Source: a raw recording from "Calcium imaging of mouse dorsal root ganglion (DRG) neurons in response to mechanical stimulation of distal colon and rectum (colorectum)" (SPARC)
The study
Colorectum, spinal nerves and attached DRGs are kept alive ex vivo in 32–34°C Krebs solution. Distension, mucosal shearing and then chemicals are applied to the colorectum while one whole DRG is filmed, to map which afferents respond and in which ganglia.

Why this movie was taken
It is one of many recordings across spinal levels, mice and stimuli, not selected for its content. It shows an L6 DRG from mouse 20200827 (zymosan group; the record does not explain the treatment). From the file name, the stimulus is probably graded colorectal distension (15 to 60 mmHg); onset times are not recorded. VGLUT2 sensory neurons express GCaMP6f, brighter when calcium rises; only a small share of them serve the colon. Left: widefield fluorescence, reduced in size. Right: the same field aligned, showing local rise over baseline relative to surroundings (black none, white 12%), lightly smoothed. It hides field-wide changes and can light up with movement, focus shifts or debris; rings or crescents during shifts are probably dust. One frame in 7 of 1225 was kept (175), so brief events can be missed. No time stamps; complete recordings in this series last about 30–35 s. Scale unknown.

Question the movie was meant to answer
Do any neurons in this ganglion change calcium during the recording, and if so where and when?

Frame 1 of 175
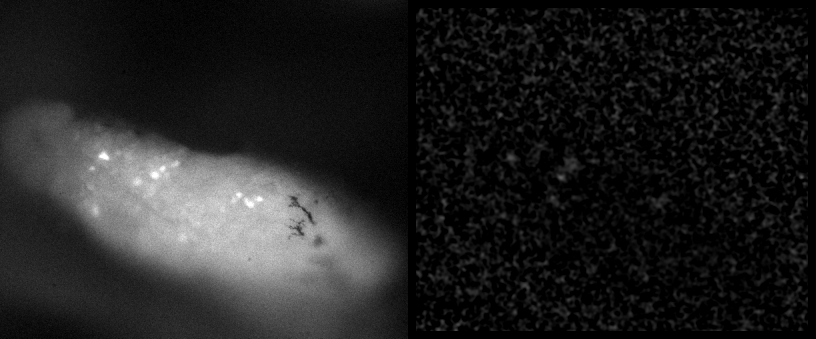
This L6 ganglion holds the cell bodies of sensory neurons whose axons split, one branch running to peripheral targets and the other to the spinal cord. Only a small share serve the colorectum. When distension stretches the gut wall, mechanosensitive endings there fire, and spikes that invade the soma open voltage-gated calcium channels. GCaMP6f then brightens within tens to hundreds of milliseconds and fades over longer as the cell clears calcium, so a brighter soma reports firing in its distant ending. The experiment asks which somata do this, probably as pressure steps from 15 to 60 mmHg.

At the start the ganglion looks quiet. VGLUT2 neurons packed through it give a diffuse glow, much of it out of focus, and a few clusters of somata stand out against it. Their steady brightness could mean strong expression, high resting calcium or injured cells, and does not by itself show firing. The dark branched patches toward one end are probably pigment cells in the capsule, common in dark-coated mice, though debris is possible. Local rise over baseline is near noise, with only faint patches near the bright somata; these could be weak calcium differences or slight misalignment, so I would not call any neuron active yet.

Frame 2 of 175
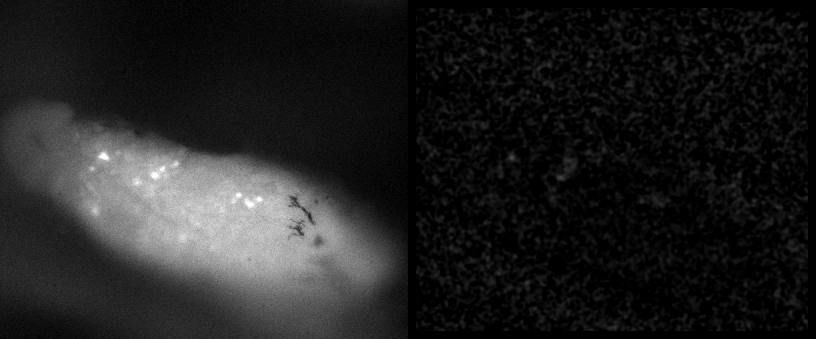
The ganglion stays quiet over this interval, roughly 0.2 s if the recording ran the usual 30–35 s. No soma brightens, so there is no sign yet that spikes from distant endings are reaching these cell bodies and loading them with calcium.

The faint patches over one bright soma and the neighbouring cluster persist in the same places while the speckle around them reshuffles, so they are probably not pure noise. They are no stronger than before, perhaps slightly weaker. These neurons may have started a little above their baseline and be slowly clearing calcium, but a small shift or focus change would also leave weak residues beside such bright cells, and the curved shape of the patch at the cluster fits that. A fall over the coming frames, confined to these somata, would favour calcium clearance.

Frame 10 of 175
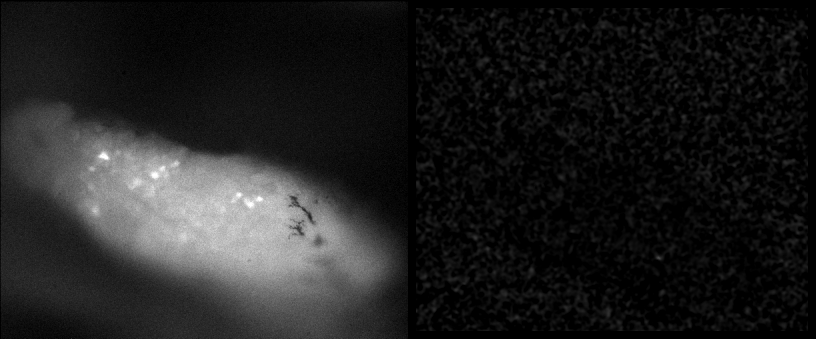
One neuron begins to gain calcium at the end of this interval, the first hint that spikes are reaching a soma in this L6 ganglion. The cell lies at the edge of the middle bright cluster and was lost in the surrounding glow. It starts to brighten in the unprocessed fluorescence about 0.4 s before the current frame and is now roughly a tenth above its opening level, although the local-rise view barely shows it yet. The ganglion twitches slightly just before and during this rise, so the gut may have been stretched, but two nearly simultaneous changes do not prove that. Its brighter neighbours show no matching rise.

The weak patches at the bright somata sink into the noise. The broad, curved one goes first, within about half a second, while a small spot beside it lingers. Clearance of a little leftover calcium could give this fall, but the curved patch was wider than a single soma, and a weaker haze near the other bright cluster faded with it, so a slight settling of tissue or focus is at least as likely. A new speck near the ganglion's lower margin is much smaller than a soma and probably dust.

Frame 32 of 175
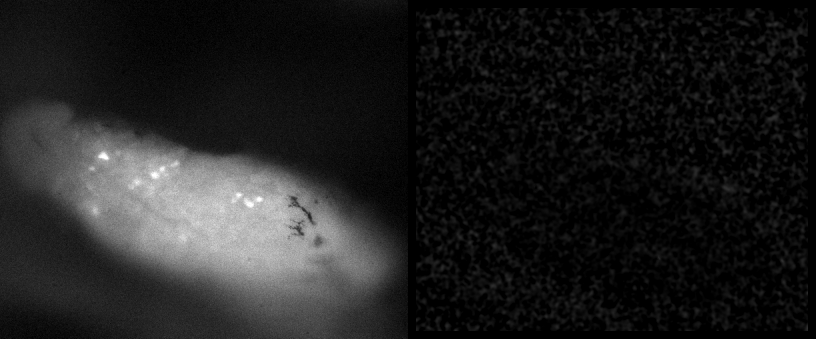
The neuron at the edge of the middle bright cluster completes a clear calcium event, the first convincing one in this ganglion. Its soma climbs over roughly 1.5 s to about a quarter above its opening level in the unprocessed fluorescence, sags and partly recovers, and stays high for nearly 3 s in all. It then falls by more than half within about 0.8 s. The signal is compact and stays in place, and the brighter neighbours show nothing comparable, so movement, focus or dust is unlikely. The cell does not quite reach rest: the local-rise view goes dark while the soma is still nearly a tenth above its opening level, and over the last two frames it brightens slightly again.

A single spike would give a brief peak and decay, so the plateau suggests repeated spikes adding calcium about as fast as pumps and mitochondria remove it, and its unevenness suggests that the firing varied. In recordings of other ganglia in this series the tissue shifts at about the time this event began, so a first, low pressure step is a likely cause, and the early fall would then be adaptation. Spontaneous firing remains possible without a pressure record. No other soma joins it, as expected if few cells here serve the colon.

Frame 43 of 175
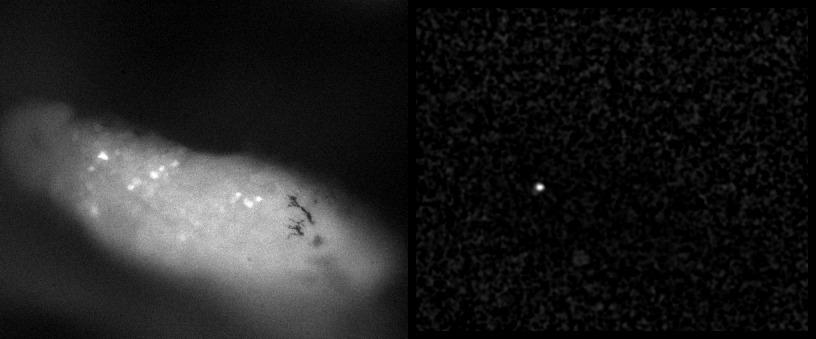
The same neuron fires strongly. Its soma first completes a small calcium transient, peaking just under a fifth above its opening level and nearly gone within about 1.3 s, as a short volley of spikes would leave. Then, about 0.4 s before the current frame, it jumps by nearly a fifth between two successive frames and keeps climbing, reaching the 12% display limit now. Its signal has the same centre as the first event, so this is one cell and not a neighbour, and its bright neighbours stay unchanged.

So abrupt a start suggests a high-frequency burst, each spike letting in calcium faster than the soma can clear it. The ganglion shifts slightly sideways about 0.2 s before the jump. That order fits the gut being stretched further and a mechanosensitive colonic afferent firing in response, although a single coincidence is weak evidence.

A faint round patch near the lower margin has held its place for about 0.8 s. It could be a deeper, out-of-focus neuron with a rise of only a percent or two, or dust, and is too weak to call.

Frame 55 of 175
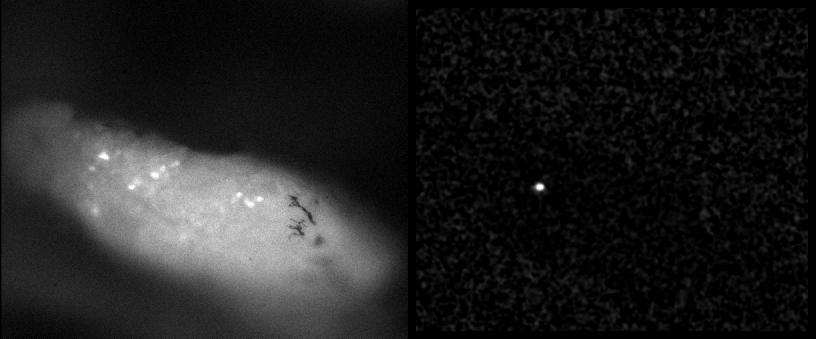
The neuron at the edge of the middle cluster keeps its calcium high for the whole interval, about 2 s. Its soma stays at the 12% display limit. In the unprocessed fluorescence, which is only partly clipped, it climbs for another half second or so to about 40% above its opening level, clearly more than in the first event, then eases slightly to around 36%. Its bright neighbours do not rise, so the signal belongs to this cell. After the first event the signal fell by more than half within a second, so a soma that clears calcium at that rate must still be receiving spikes to stay this high.

An early peak followed by a slightly lower, sustained level is what a slowly adapting afferent under maintained gut stretch would produce, though prolonged spontaneous firing would look similar.

The faint round patch near the lower margin persists for about 1.5 s, then fades into the noise. Its fixed place and gradual loss fit a small transient in a deep neuron, though dust or a focus change remains possible. No other soma convincingly joins in.

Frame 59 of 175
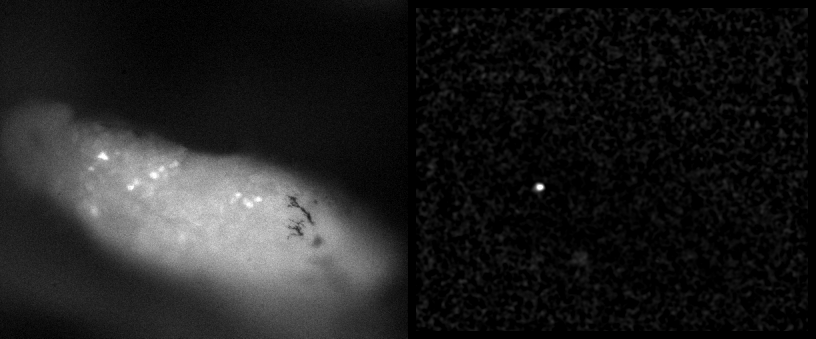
The same neuron keeps its calcium high for another 0.7 s or so, making about 3 s in all, already longer than the whole plateau of the earlier event. Its soma stays at the 12% display limit throughout, with no visible decline, which makes continued spiking somewhat more likely than slow clearance, although clipping could hide a gradual fall. The ganglion shifts very slightly, yet its other bright somata leave no residue, so movement does not explain the signal. A faint shoulder now beside this soma could come from that shift or from a weakly active neighbour.

A weak, diffuse patch returns near the lower margin over the last two or three frames. Its reappearance in the same region as the earlier patch slightly favours a deep, blurred neuron with small repeated calcium rises, but it is barely above noise, and a focus change or dust could also explain it. No other neuron is recruited, so there is still only one clear responder.

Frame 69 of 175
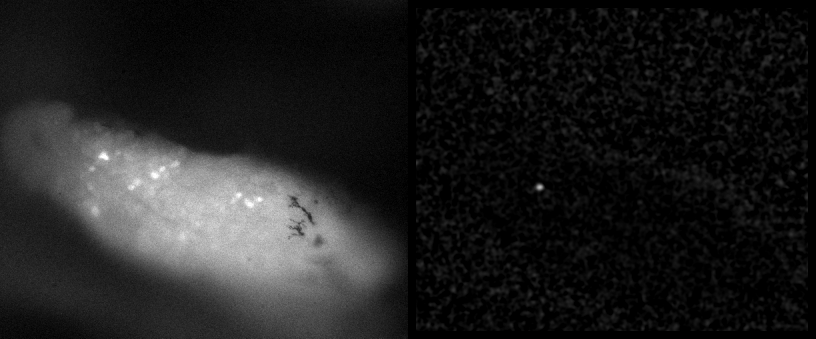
The active neuron has begun to recover, so its spike train has probably slowed or stopped. Its soma stays at the 12% display limit for roughly another 1.3 s, making nearly 5 s in all. In the unprocessed fluorescence it holds about 36% above its opening level almost to the end of that time, then falls to about 25% over the last half second or so. The calcium load was therefore sustained and then dropped, and had not been draining away unseen above the limit.

A train that runs for nearly 5 s and stops this sharply suggests that its drive was removed. In recordings of other ganglia in this series the tissue shifts back at about this time, so release of pressure is a good candidate, although adaptation or the end of a spontaneous burst cannot be excluded.

The faint shoulder beside the soma fades while the main signal is still saturated, so a second active neuron there has little support. The lower-margin patch also sinks into noise. A weak, elongated band along the upper edge of the ganglion toward the pigmented end spans far more than one soma, and a slight shift or focus change explains it better than recruitment.

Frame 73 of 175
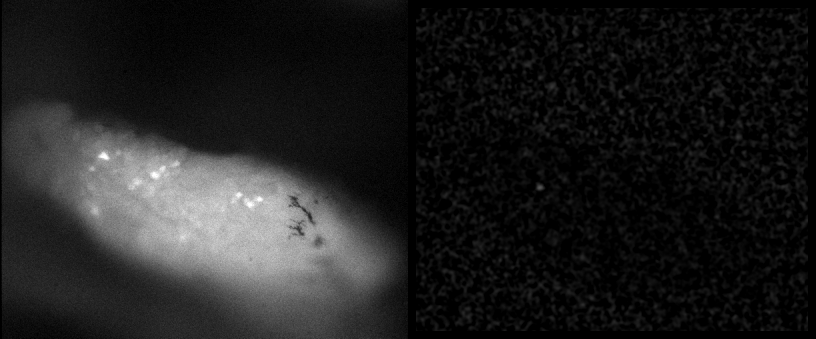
The active neuron is clearing its calcium, with no sign of a renewed spike train. Over roughly 0.8 s its soma falls steadily from about 23% to 15% above its opening level in the unprocessed fluorescence. Taken with the preceding frames this is a smooth decay that halves about every 1.1 s. The near-level last two frames of the local-rise view are a product of its smoothing in time, since the cell itself keeps dimming.

At this pace pumps and mitochondria would have removed most of a load delivered only at the start, so spiking very probably continued through most of the plateau. The smooth fall fits firing that stopped cleanly, leaving the soma to clear what was already inside. It is somewhat slower than after the first, smaller event, perhaps because a larger load takes longer to remove. Whether gut pressure fell or the afferent adapted cannot be read from the soma alone.

The broad band along the upper edge fades over the same interval without resolving into somata, so recruitment there remains unlikely. No second neuron convincingly responds.

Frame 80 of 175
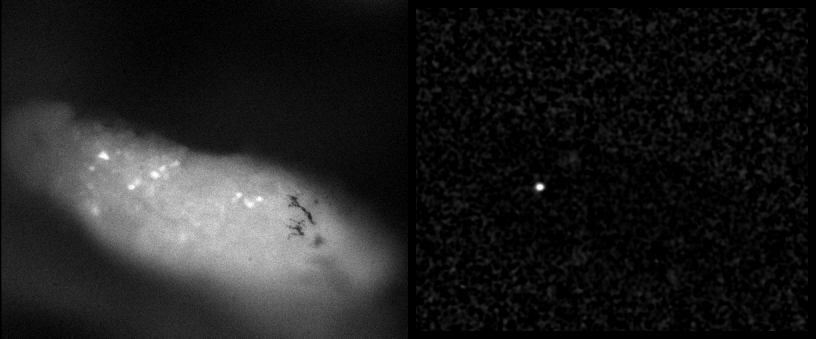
The same neuron fires again before it has finished recovering, after a pause of only about 1.5 s. In the unprocessed fluorescence its soma jumps from about 15% to 24% above its opening level between two successive frames and reaches about 34% within 0.6 s, then holds there for the rest of the interval. So rapid a reload needs a new burst of spikes letting in calcium faster than the cell clears it; release from mitochondria alone would hardly be so steep.

The ganglion itself shifts as this burst begins and stays displaced through the interval. The stronger earlier burst also followed a small shift, so a mechanical event such as a further pressure step or a gut contraction is now a better explanation than spontaneous bursting. The shift cannot fake the signal, because the bright neighbours do not change like this soma.

A faint patch beside the brightest somata of the middle cluster persists for about 0.6 s. It is broader than a soma, so a deep neuron is possible, but the shift could explain it. Weaker patches near the lower margin fade almost at once. Only one neuron responds convincingly.

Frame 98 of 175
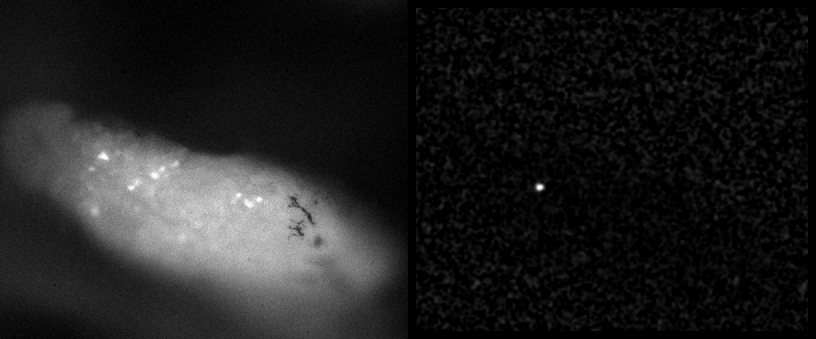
The same neuron keeps its calcium high for most of another 3.5 s, but its firing falters once. For about 2 s its soma holds around 35% above its opening level in the unprocessed fluorescence. It then dips to about 27% for roughly half a second, and returns to about 33–34% for the rest of the interval. The local-rise view shows the same dip as a brief slip below the display limit. The bright neighbours do not dip, so this belongs to the cell.

For the soma to lose about a quarter of its signal and regain it, spiking probably slowed or paused for a few tenths of a second and then resumed. The afferent may have begun to adapt and then been driven again, perhaps as the gut wall relaxed and contracted around it. The ganglion stays displaced through the dip, which suggests that the mechanical stimulus itself was still present.

Sustained discharge with one lapse fits a slowly adapting afferent under maintained stretch. The faint patch near the brightest middle somata has sunk into noise and the rest of the ganglion stays at baseline, so this remains the only clear responder.

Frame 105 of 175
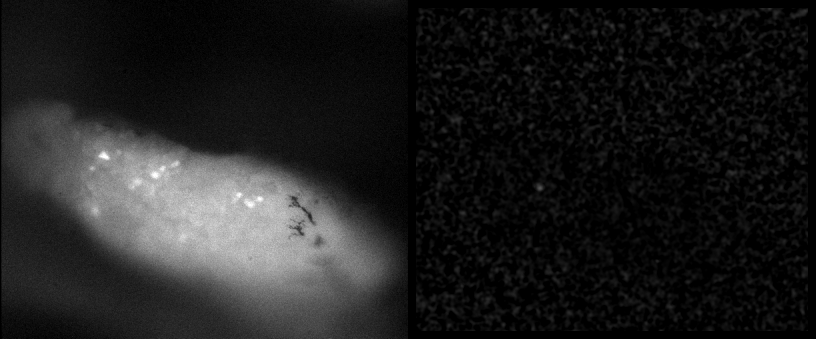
The neuron's second long spike train has ended, or slowed sharply, and the soma is clearing its calcium. In the unprocessed fluorescence its signal falls smoothly from about 28% to 13% above its opening level over a little more than a second, with no leveling, while its bright neighbours hold steady.

This recovery repeats the one after the previous train closely: both halve about every 1.1 s. Two matching single-phase falls look like the soma's own clearance by pumps and mitochondria after firing stops, so neither residual spiking nor late release from mitochondria is needed to explain them.

The ganglion shifts back toward its earlier position just before this fall begins, having moved the other way when the train started. A train that begins and ends with a displacement of the tissue is hard to explain by an intrinsic bursting rhythm and points to stretch being applied and then released, though the pressure itself is not recorded. No other neuron responds.

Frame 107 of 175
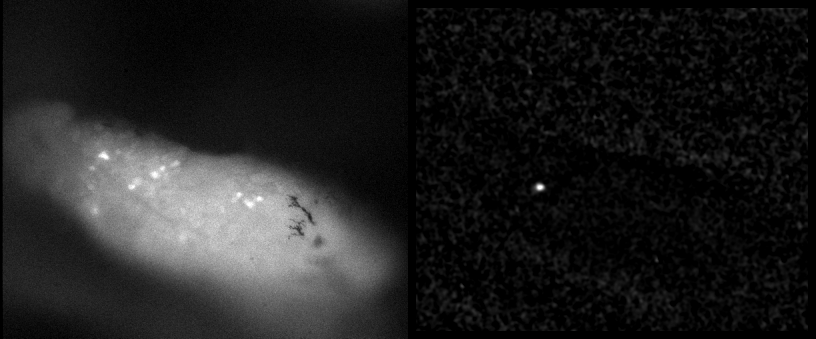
The neuron starts a third strong spike train before it has cleared the last one. Its soma climbs from about 13% to 32% above its opening level within 0.4 s in the unprocessed fluorescence, faster than the previous reload, so closely spaced spikes are probably delivering a new calcium load.

Counting the smaller first event, this cell has now begun to respond four times, each about 6 s after the last. The ganglion shifts again about 0.2 s before this train, leaving a weak band along its upper edge, and it also moved at the three earlier onsets. In related work distension was given as 15, 30, 45 and 60 mmHg steps of 5 s each (PMC6513768), and ganglia from other mice in this series shift at these same four times. The trains are therefore probably driven by the pressure steps, with the small first response belonging to the lowest. Pulling on the nerve by the moving gut could contribute. Movement alone would not make just this soma bright, and no second neuron responds.

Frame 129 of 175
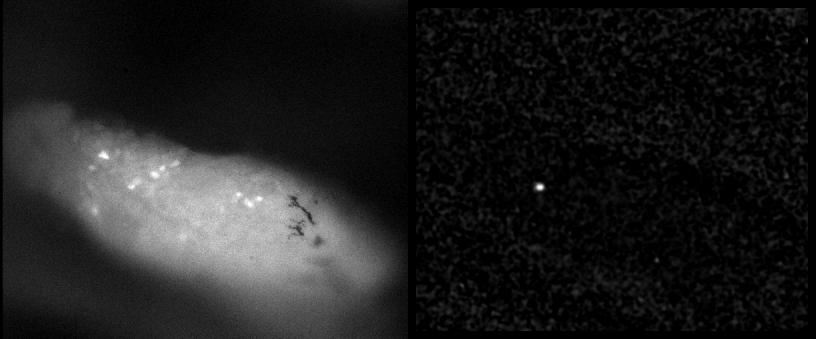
The neuron carries its third strong spike train through this whole interval, about 4 s, so its plateau now roughly matches the previous two in length. Its soma stays near the 12% display limit and remains distinct in the unprocessed fluorescence, with no lapse like the one late in the second train.

The level is not constant. In the unprocessed fluorescence the soma peaks near 39% above its opening level within the first second, holds around 36% for the next 2 s, then declines to just under 30%. Because the cell clears calcium within a second or two, such a decline means that its spike rate is falling while the train continues, as in an afferent that adapts slowly to maintained stretch. Sensor or calcium-channel changes could contribute.

The ganglion stays displaced throughout this train, which keeps the link between mechanical stimulus and firing. The weak upper-edge band follows that displacement and local contrast, not recruitment. No second neuron joins; a speck near the lower margin is far smaller than a soma and is probably dust exposed by the shift.

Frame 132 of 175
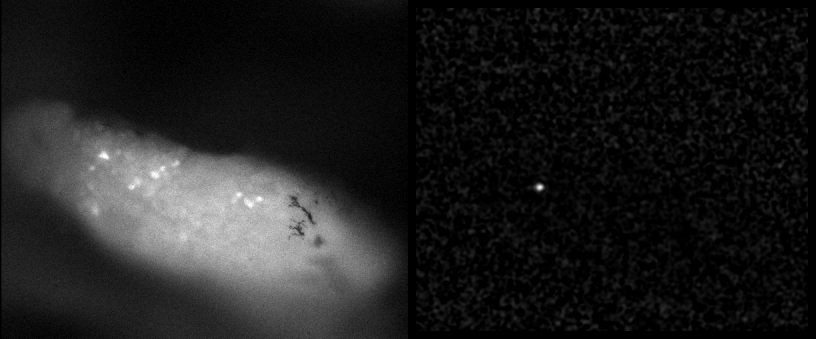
The neuron still holds a large calcium load, but its third train is probably ending. Over about 0.6 s its soma stays near 30% above its opening level in the unprocessed fluorescence, below the nearly 40% it reached early in the train, and its signal in the local-rise view slips just below the limit by the end. The change within this interval is small, so a steeper drop over the next few frames is needed to show that spiking has stopped.

At nearly 5 s, this plateau is about as long as the two before it. Similar durations for three trains fit stretch steps of fixed length, and the lower level late in this one fits an afferent adapting to the stimulus.

The lower-margin speck fades as the ganglion begins to move back slightly, which supports dust rather than a recruited neuron. No second neuron responds.

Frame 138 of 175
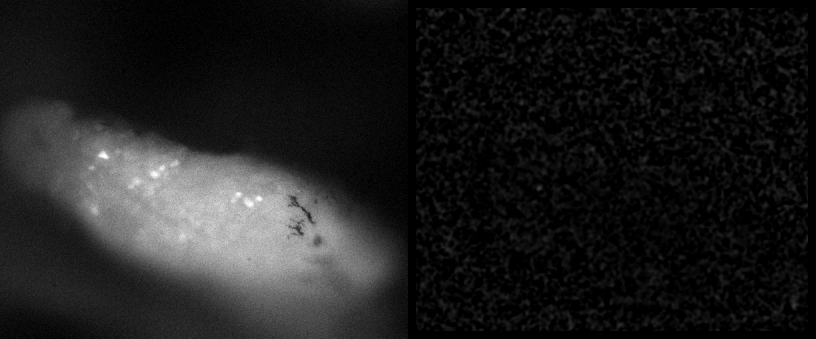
The neuron's third spike train has now stopped or slowed sharply, confirming the recovery suspected earlier. In the unprocessed fluorescence its soma falls from about 27% to 13% above its opening level over roughly 1.2 s, while its bright neighbours hold steady, so calcium is being cleared by pumps and mitochondria and this is not a focus change.

The fall halves about every 1.1 s, the same pace as after the two earlier long trains. Three matching recoveries suggest that clearance is a stable property of this soma and that firing ended cleanly each time.

The ganglion shifts back toward its resting position as the fall begins, as it did at the end of the second train, so release of stretch is the likeliest reason the spikes stopped. Both earlier pauses ended with a reload about 1.5 s after the fall began, so silence from here would argue against a fixed bursting rhythm and fit the end of a stimulus series. No other neuron responds.

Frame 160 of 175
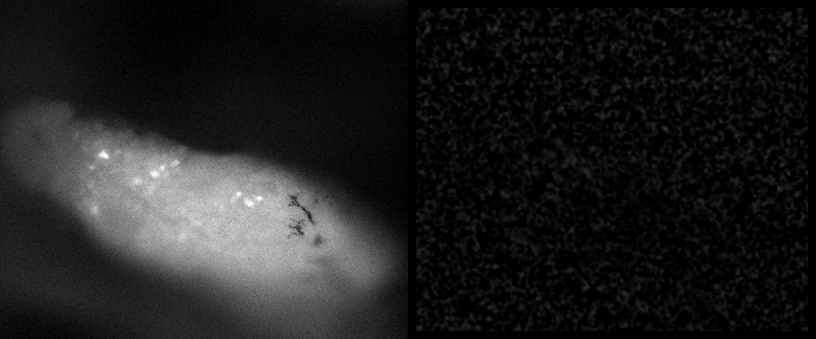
The neuron is silent after its third train and its soma finishes clearing the calcium load. The faint remaining signal leaves the local-rise view within about 0.5 s, but in the unprocessed fluorescence the soma is still about 12% above rest at the start of the interval, about 6% after a second and 3% after two. It reaches its opening level only after roughly 3 s. This long tail continues the same decay, halving about every 1.1 s, so neither late spikes nor delayed mitochondrial release is needed to explain it. Its bright neighbours stay steady.

A single weak spike could go unseen between the sampled frames, but another long train would not. The earlier responses began about 6 s apart and the next would have been due near the start of this interval. Its absence argues against a fixed intrinsic rhythm and fits a stimulus that ended after four steps; an irregular spontaneous bout is less likely but not excluded.

A weak, broad patch beside the cell about midway through is no stronger than passing noise. No other neuron is recruited.

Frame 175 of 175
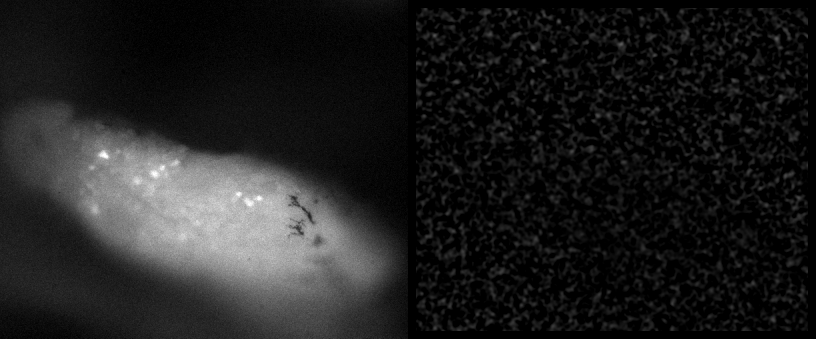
The ganglion stays quiet for the last 3 s or so. The neuron that fired three long trains is back at its opening level, and no other soma gains calcium. Its last train ended about 8 s ago, several times longer than the pauses between trains, so the response had ended rather than paused. The grain strengthens in the final frame across the whole field, including outside the ganglion, so it is noise, probably from less smoothing at the end of the record.

Over the whole recording, one neuron at the edge of the middle bright cluster responded convincingly: a smaller event of nearly 3 s, a brief aftershock, then three stronger plateaus of nearly 5 s each. All came from the same soma. The four main onsets are about 6 s apart, coincide with small shifts of the ganglion, and match the times at which other ganglia in this series move, so graded distension is the likely cause although no pressure trace accompanies the movie. A cell that answers all four steps would be a low-threshold stretch-sensitive afferent. Such sparse activity fits a ganglion where few somata serve the colon, and weak or deep responders could have been missed.

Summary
DRG somata send one axon branch to the periphery and one to the spinal cord. When peripheral endings fire, spikes invading the soma admit calcium, GCaMP6f brightens, and the signal fades as pumps and mitochondria clear the load. Times are approximate, assuming about 0.19 s per kept frame.

One soma at the edge of the middle bright cluster responded four times. From about 1.5 s it rose to roughly a quarter above rest and stayed up for nearly 3 s, with a brief small transient at about 6 s. Three stronger rises followed, each about 35–40% above rest in the unprocessed fluorescence (partly clipped at the peaks): about 7.7–12.5 s, 14–18.5 s and 20–25 s. The second dipped briefly near 17.5 s and the third sagged toward its end. Each of these decayed with a half-time of about 1.1 s; the first two decays were cut short by the next rise and the last reached rest at about 29 s. The plateaus suggest repeated spiking, although spikes were not recorded. No other neuron convincingly joined in.

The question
Yes, at least one neuron changes calcium. The movie answers where and when clearly for this cell, but partly for the whole ganglion. The soma is quiet in frame 1, raised in frame 19, strongly raised in frames 43, 80 and 120, and at rest in frame 175. Frames 66–73, 98–105 and 132–156 show its recoveries. It stays compact and fixed while its neighbours hold steady, so movement is unlikely. Weak, deep, brief or field-wide responses could be missed, including a faint, blurred patch near the lower margin that rose by only a percent or two. The onsets come about 6 s apart, the ganglion itself shifts slightly at each, and ganglia from two other mice in this series shift at the same four times. Distension in 5 s steps of 15, 30, 45 and 60 mmHg is described for this kind of preparation (PMC6513768). Distension is therefore the likely cause, but no pressure trace proves it.

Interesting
1. The cell answers all four probable pressure steps, weakly to the first, as a low-threshold stretch-sensitive afferent would. In a second recording of the same ganglion the same soma ignores the first step, responds late in the second and third and promptly in the fourth. Its threshold may vary between runs, or one run may have changed the next. Repeated distensions with a pressure record would tell; cutting the nerve between colon and ganglion would confirm the source, and shearing the mucosa would separate muscular from muscular-mucosal classes.

2. The responder is hardly visible at rest, while the brightest somata stay silent. Bright cells may express more sensor, hold high resting calcium, be damaged or simply not serve the colon. The contrast is clear, its meaning a guess. A depolarising potassium pulse at the end would show whether bright cells can still respond, and a colonic retrograde tracer would show which cells serve the gut.

3. The calcium level varies within a step: an early fall in the first, a short lapse in the second and a decline of about a quarter by the end of the last. Since this soma clears calcium within a second or two, these probably reflect changing spike rate, through adaptation or movement of the gut wall. Full-rate traces with axonal recording and a film of the gut would separate these.

